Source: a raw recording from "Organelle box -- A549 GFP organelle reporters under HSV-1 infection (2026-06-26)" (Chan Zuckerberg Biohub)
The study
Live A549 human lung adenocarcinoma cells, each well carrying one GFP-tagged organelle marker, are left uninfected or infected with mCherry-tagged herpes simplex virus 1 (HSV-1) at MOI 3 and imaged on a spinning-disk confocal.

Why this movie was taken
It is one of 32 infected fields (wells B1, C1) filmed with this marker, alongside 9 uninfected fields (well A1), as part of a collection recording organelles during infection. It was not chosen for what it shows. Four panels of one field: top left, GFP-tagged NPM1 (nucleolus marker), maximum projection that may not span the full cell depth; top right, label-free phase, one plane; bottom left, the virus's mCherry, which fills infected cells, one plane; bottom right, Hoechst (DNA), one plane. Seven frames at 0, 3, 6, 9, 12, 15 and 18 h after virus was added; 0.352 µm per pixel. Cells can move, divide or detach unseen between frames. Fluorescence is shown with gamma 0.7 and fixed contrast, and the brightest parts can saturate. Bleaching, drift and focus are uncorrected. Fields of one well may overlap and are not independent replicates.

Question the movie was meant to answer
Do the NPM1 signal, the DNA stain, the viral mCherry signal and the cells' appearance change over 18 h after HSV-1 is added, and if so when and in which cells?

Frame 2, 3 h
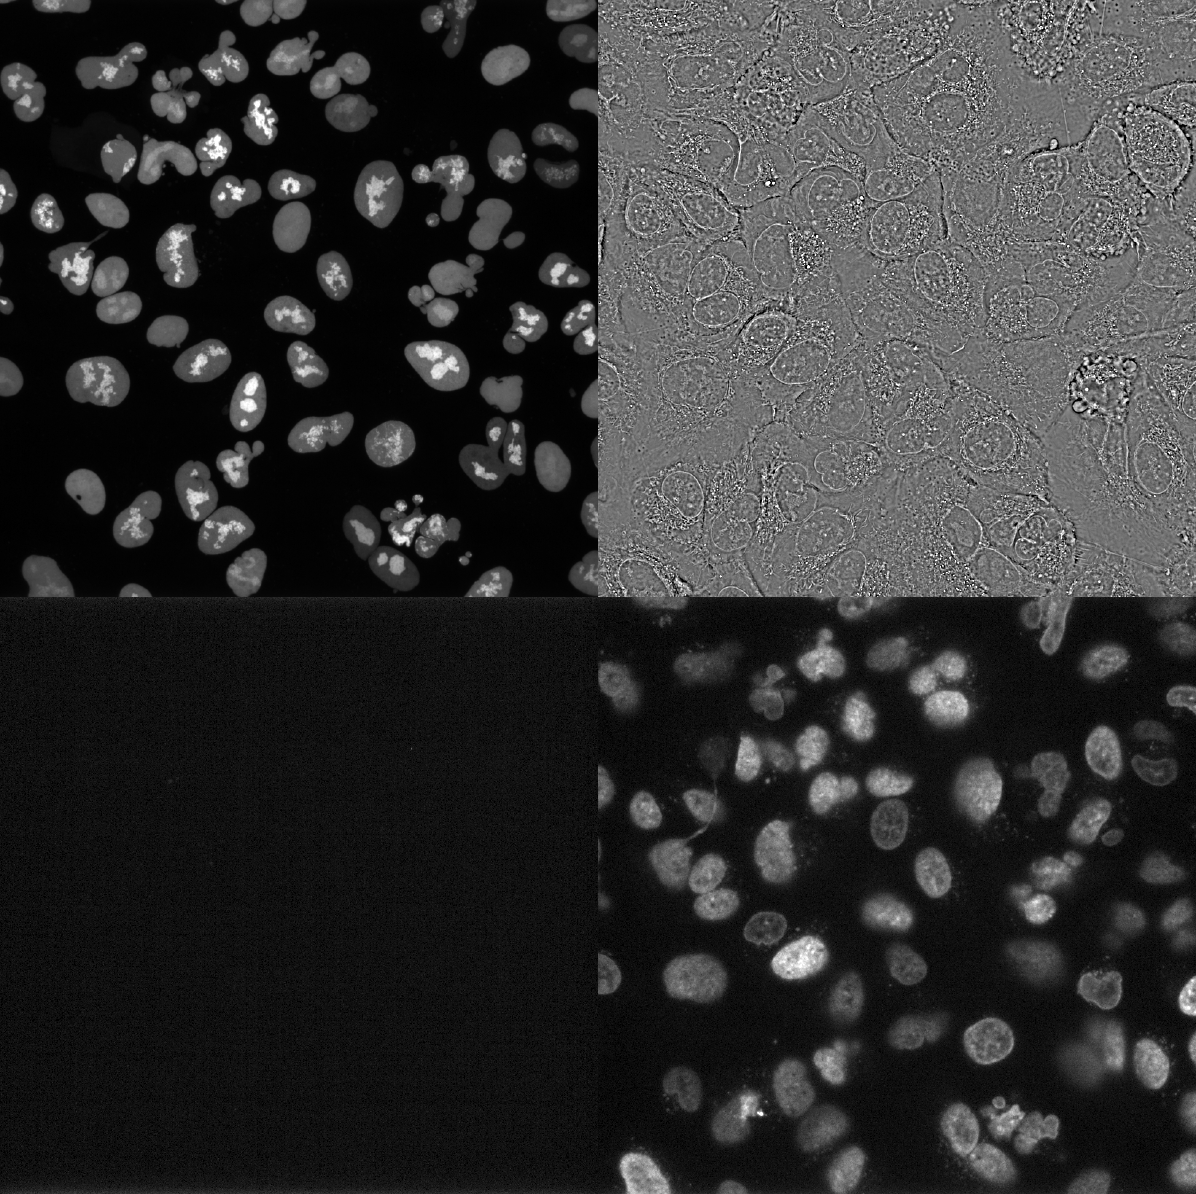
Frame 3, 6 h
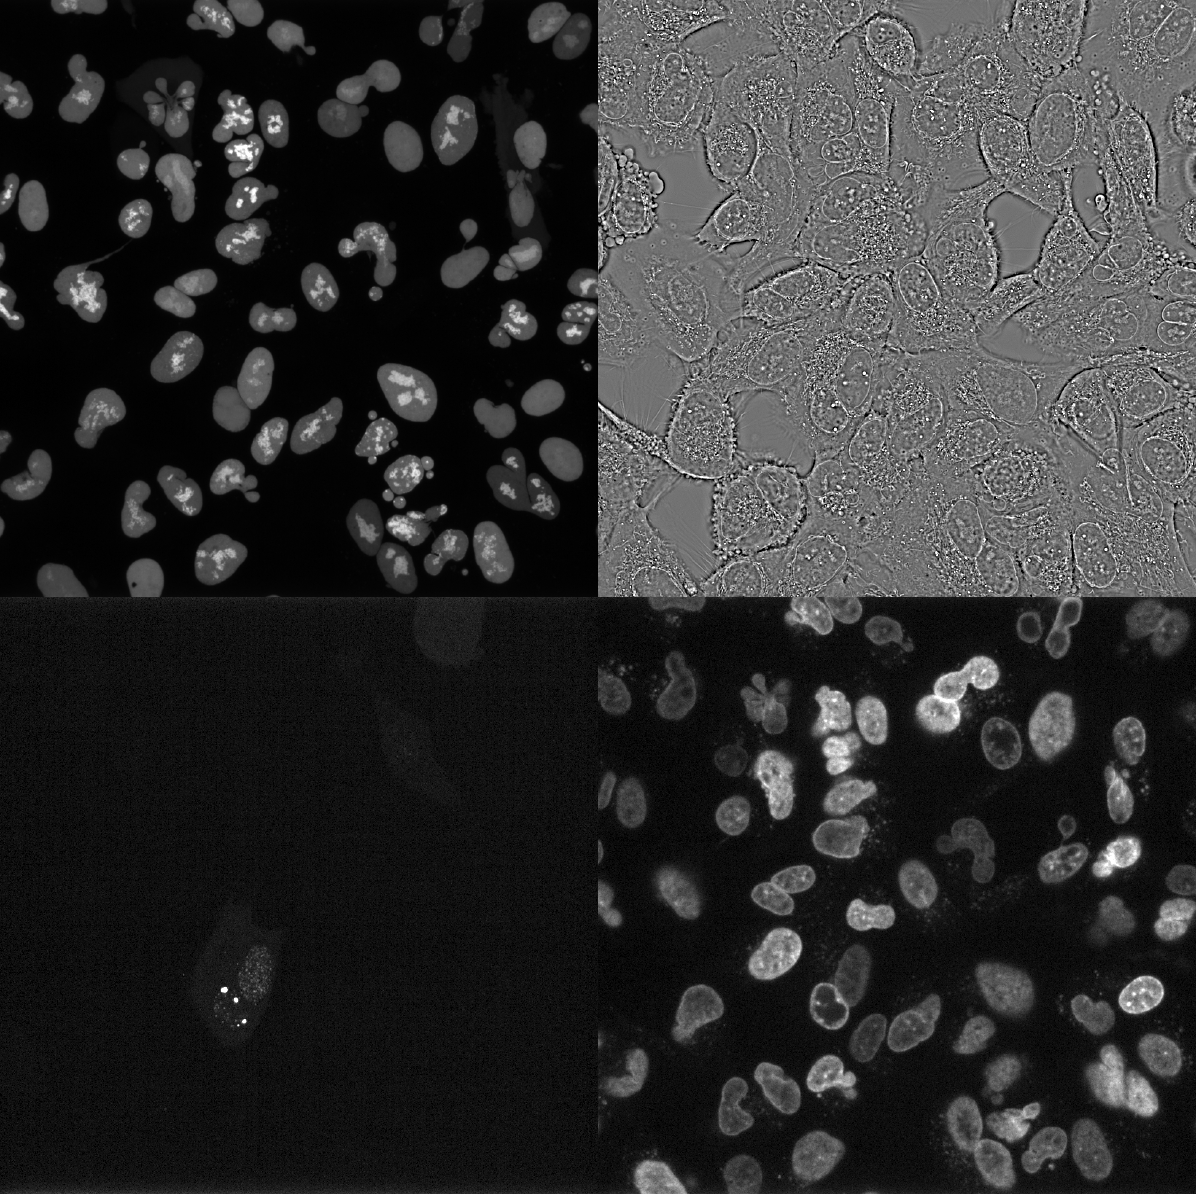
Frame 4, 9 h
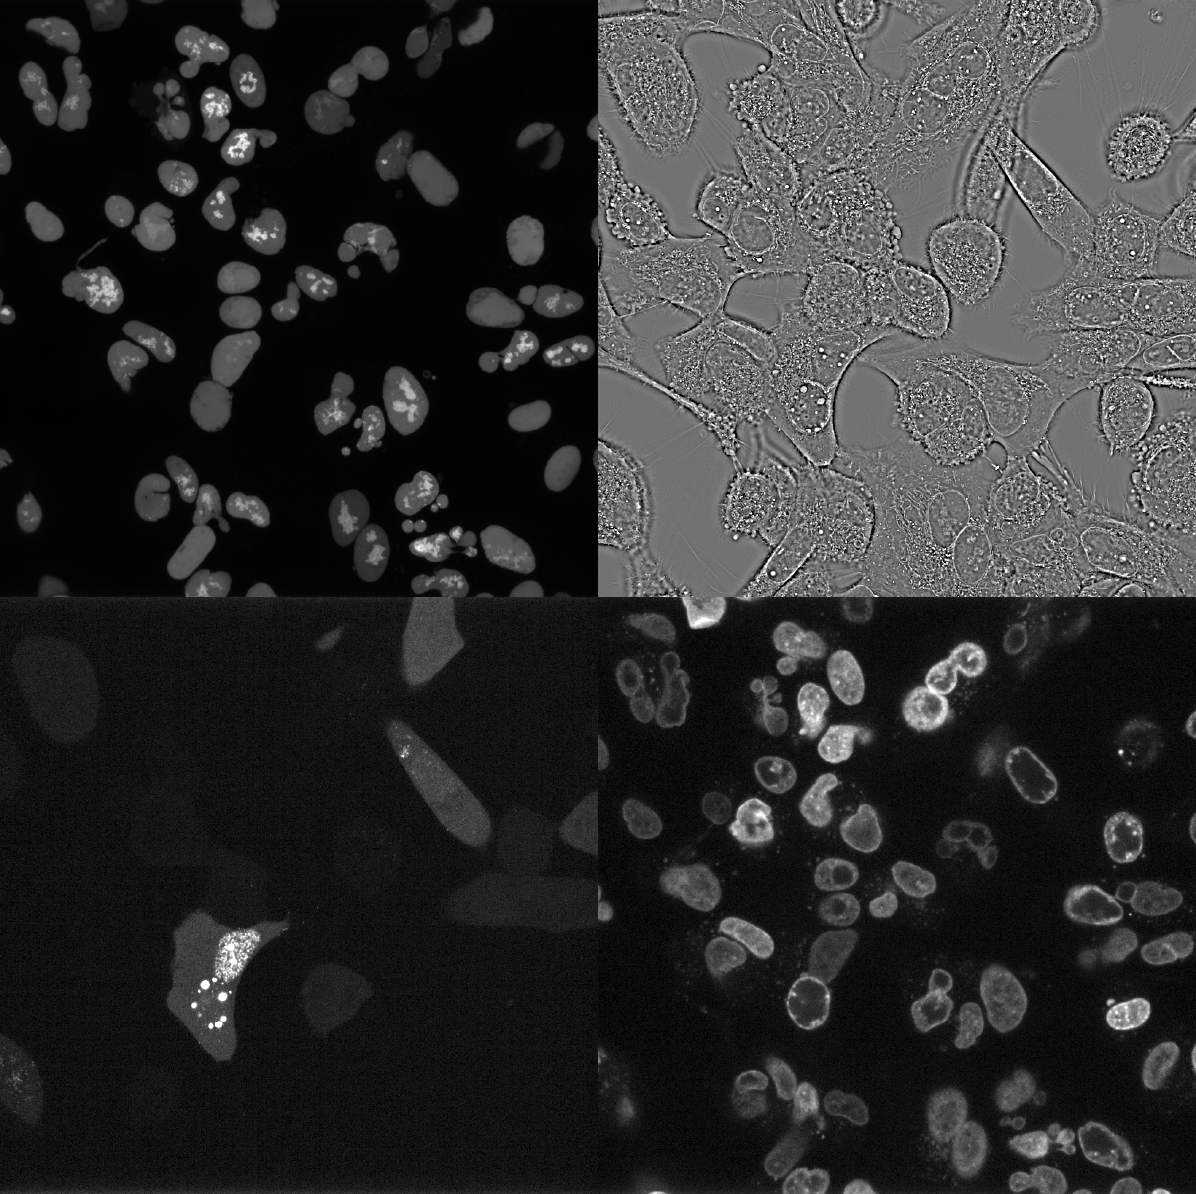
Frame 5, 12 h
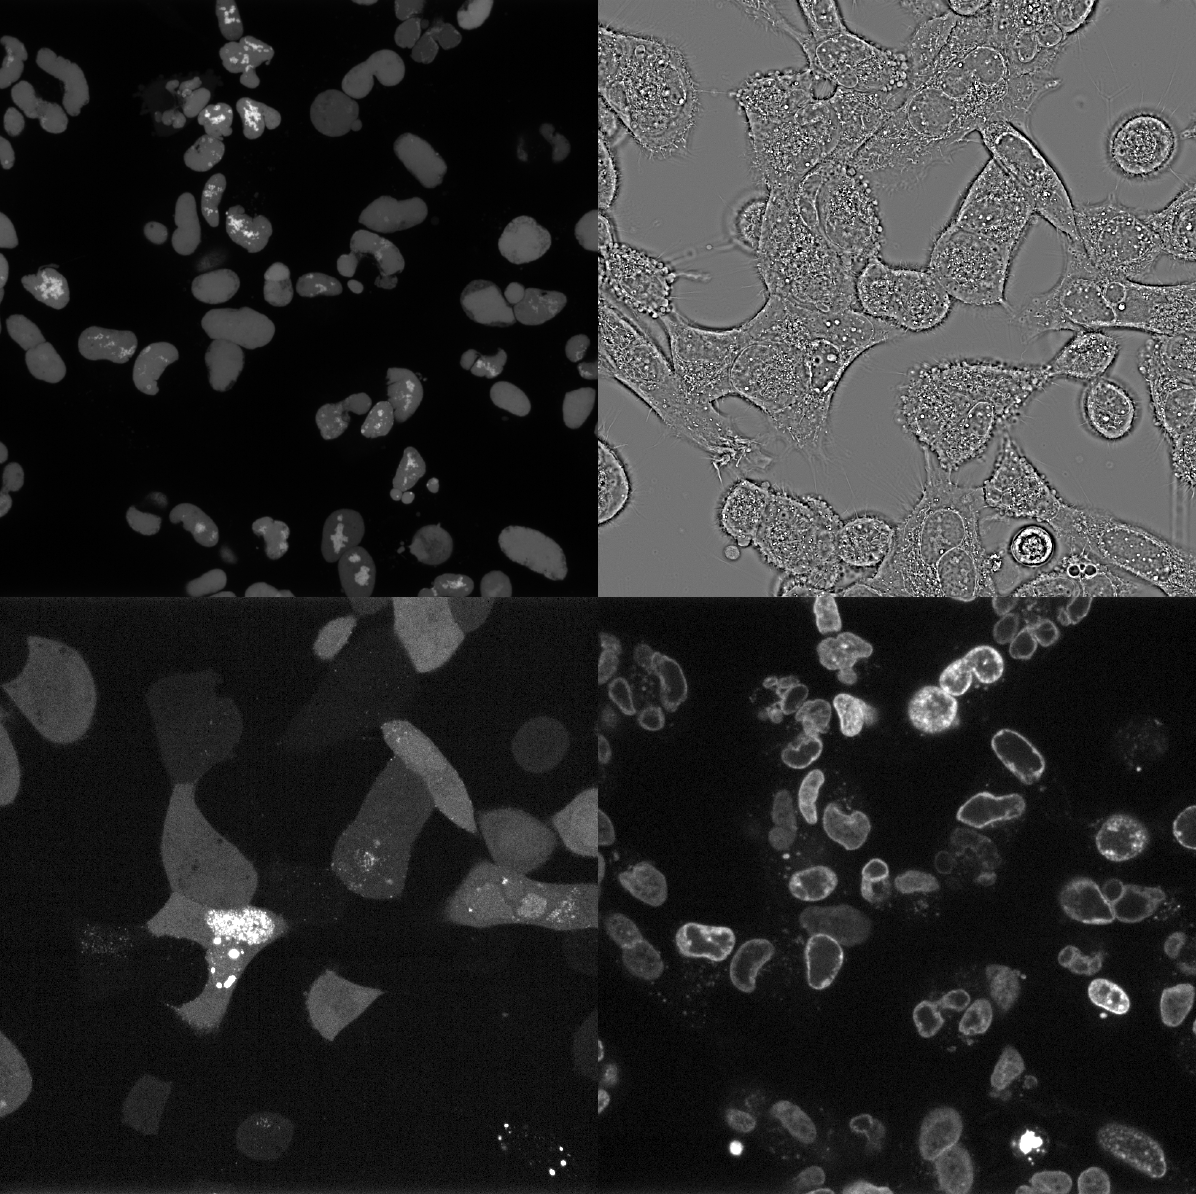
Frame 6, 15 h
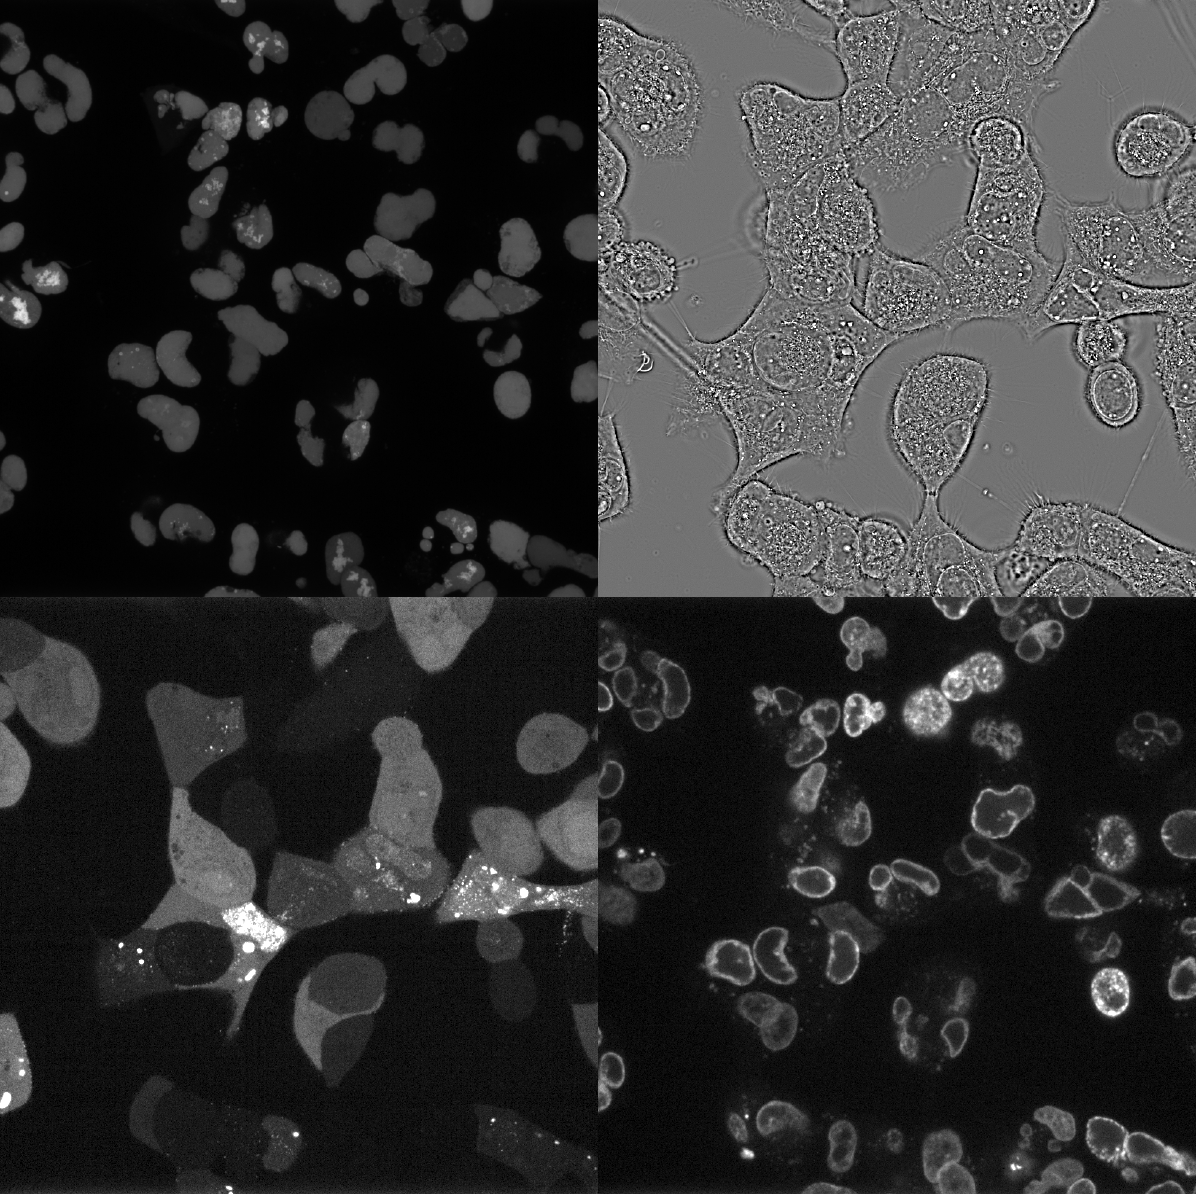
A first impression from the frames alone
Two nuclei in one cytoplasm run different nuclear infection programmes. One nucleus holds a few large mCherry foci, swells and loses interior Hoechst by 9 h. Its partner fills with dense fine speckles, keeps faint nucleoli at 6 h and shows no obvious chromatin emptying at 9 h. Shared cytoplasm largely equalizes soluble viral protein made there, so the difference points to something local to each nucleus, such as genome number, import or nuclear state. The cause is inference.

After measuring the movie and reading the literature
Two nuclei of one herpes-infected cell differ
In one herpes-infected cell, two nuclei that had been far apart at 3 h and appeared to share a cytoplasm by 9 h looked different for hours: one pushed its DNA to the rim and held a few large viral-protein spots, the other filled with fine specks and kept its DNA spread out.

The tests that would settle this, a membrane stain, a z-stack of mCherry and Hoechst, and viral-genome labelling, cannot be run here. The claim rests on one cell.

In that cell the contrast is real. Nucleus A has DNA at the rim, no nucleoli and a few large mCherry foci by 6 h. Nucleus B has evenly spread DNA, faint nucleoli at 6 h and dense fine specks. At 9 h the Hoechst log2 rim/core ratios are +1.24 and +0.10 and speck fractions 0.17 and 0.90, with similar values at 12 h. B is still unringed at 18 h. The difference is partly one of degree: A also has faint specks, and B has phase-bright bodies.

A shared cytoplasm is well supported at 9 h, where mCherry on the two sides agrees within 2%, while an unfused boundary drops more than fourfold. At 12 h the ratio runs from 0.97 to 1.17 with the mask used, so that time is weaker. Overlapping unfused cells are not excluded.

The first reader missed the history. At 3 h B was alone, with three nucleoli and no neighbour within about 20 µm; A arrived by 6 h. The simplest reading is that two cells fused and brought different infection histories. This weakens the argument that a shared cytoplasm had equalised viral proteins and left a nucleus-local cause, because sharing had only just begun. Delay alone is incomplete too, since B gathers more mCherry than A yet never forms a ring.

One partial repeat exists in three other infected movies. In field_B_1_11 two cells separate in phase at 9 h look like one binucleate cell at 12 h, one nucleus ringed and one not. Its cytoplasm failed the numerical equality test, probably because bright neighbours touch the mask, and its unringed nucleus gains large foci by 15 h.

Frequency cuts both ways. Among neighbouring pairs passing an automatic same-cytoplasm filter, ring discordance alone is ordinary: 13 of 72 at 9 h and 12 of 43 at 12 h. Ring plus speck discordance is 1 of 72 (this pair) and 0 of 43. The filter is imperfect.

GFP is a projection, but the Hoechst and mCherry contrast comes from single planes and is sharp, so projection did not make it; saturation only hides B's excess.

The nearest opened paper describes heterogeneous replication compartments within one nucleus (PMC6546242); HSV-1 fusion is known (PMC5962101). What is left is one contrast between two nuclei of an apparently fused cell: a lead, cause untested.

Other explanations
1. Long-standing binucleate cell whose nuclei diverged locally (first reader's strict form): about 5%. Against: not neighbours at 3 h.
2. Two overlapping, unfused cells with similar mCherry: about 20%. For: single plane, nuclear outlines overlap from 12 h, 12 h ratio up to 1.17. Against: ratio 1.00-1.02 with no step at 9 h, against a more than fourfold step at an unfused boundary.
3. Fusion plus a lasting nucleus-intrinsic difference beyond timing: about 15%, not excluded. For: B is unringed to 18 h; in the partial repeat the unringed nucleus came from one with diffuse NPM1, the opposite of B. Against: that nucleus also gains large foci by 15 h, so the focus contrast there does not last.
4. Plane, focus, projection or saturation artefact: under 5% for 6-12 h. GFP is a maximum projection, which could superimpose two cells but not make the Hoechst or mCherry contrast. Hoechst and mCherry are single planes, and both nuclei are sharp, but a plane could miss part of a nucleus. Saturation hides B's true excess.
5. Foci are aggregates of a tagged viral protein, not replication sites: compatible with any of the above; the tag is not named.

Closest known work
Nearest: PMC6546242 (passages opened), HSV-1 review: replication compartments of co-infecting genomes mostly stay separate, few genomes start per cell, compartments in one cell differ in size and shape. Same: heterogeneous viral sites. Differs: within one nucleus. Left as new: the contrast between two nuclei that seem to share a cytoplasm, in one cell.
PMC5962101 (passages opened): HSV-1 cells fuse under some mutations or a drug. Same: fusion. Differs: nuclei counted, not staged, in passages read.
PMC3432071 (passages opened): tags on capsid protein VP26 can cause nuclear aggregates. Same: bright nuclear bodies. Differs: our tag is unknown.
PMC5019400 (passages opened): genome patterns as compartments or multiple spots. Differs: FISH in different neurons.
PMC13556964 (passages opened): syncytial HSV-1 review; no nucleus-by-nucleus comparison in passages read.
PMC5378911 (abstract only): chromatin marginalisation, the known state of A.

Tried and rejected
Against or failed:
- Partial repeat, cytoplasm ratio: 1.8 to 4.7 with a wide mask; 1.26-1.67 at 12 h and 0.58-0.91 at 15 h with narrower ones. Bright neighbours border the masks, so it is probably contaminated, but equality is not shown. By eye there is no step or membrane between its nuclei at 12 h.
- Main pair, 12 h: 0.97, 1.10-1.14, 1.17 according to mask.
- Automatic same-cytoplasm filter is imperfect: it does not prove fusion, some pairs it passes look out of focus or include neighbours in the montage, and it counts multinucleate cells more than once.
- In an earlier looser survey (299 pairs, repeated over time) the A/B rim difference was near the 90th percentile, 1.17.
- Automatic 3-to-6 h linking was unreliable: it linked B's 3 h nucleus to A; B's identity rests on shape and its three NPM1 patches, by eye.
- Other automatically flagged speckled nuclei mostly looked like segmentation or cytoplasm errors.
Not possible here: membrane stain, z-stack of mCherry/Hoechst, genome labelling, finer time steps. All ten literature searches were used; older heterokaryon papers may lie outside the open corpus.

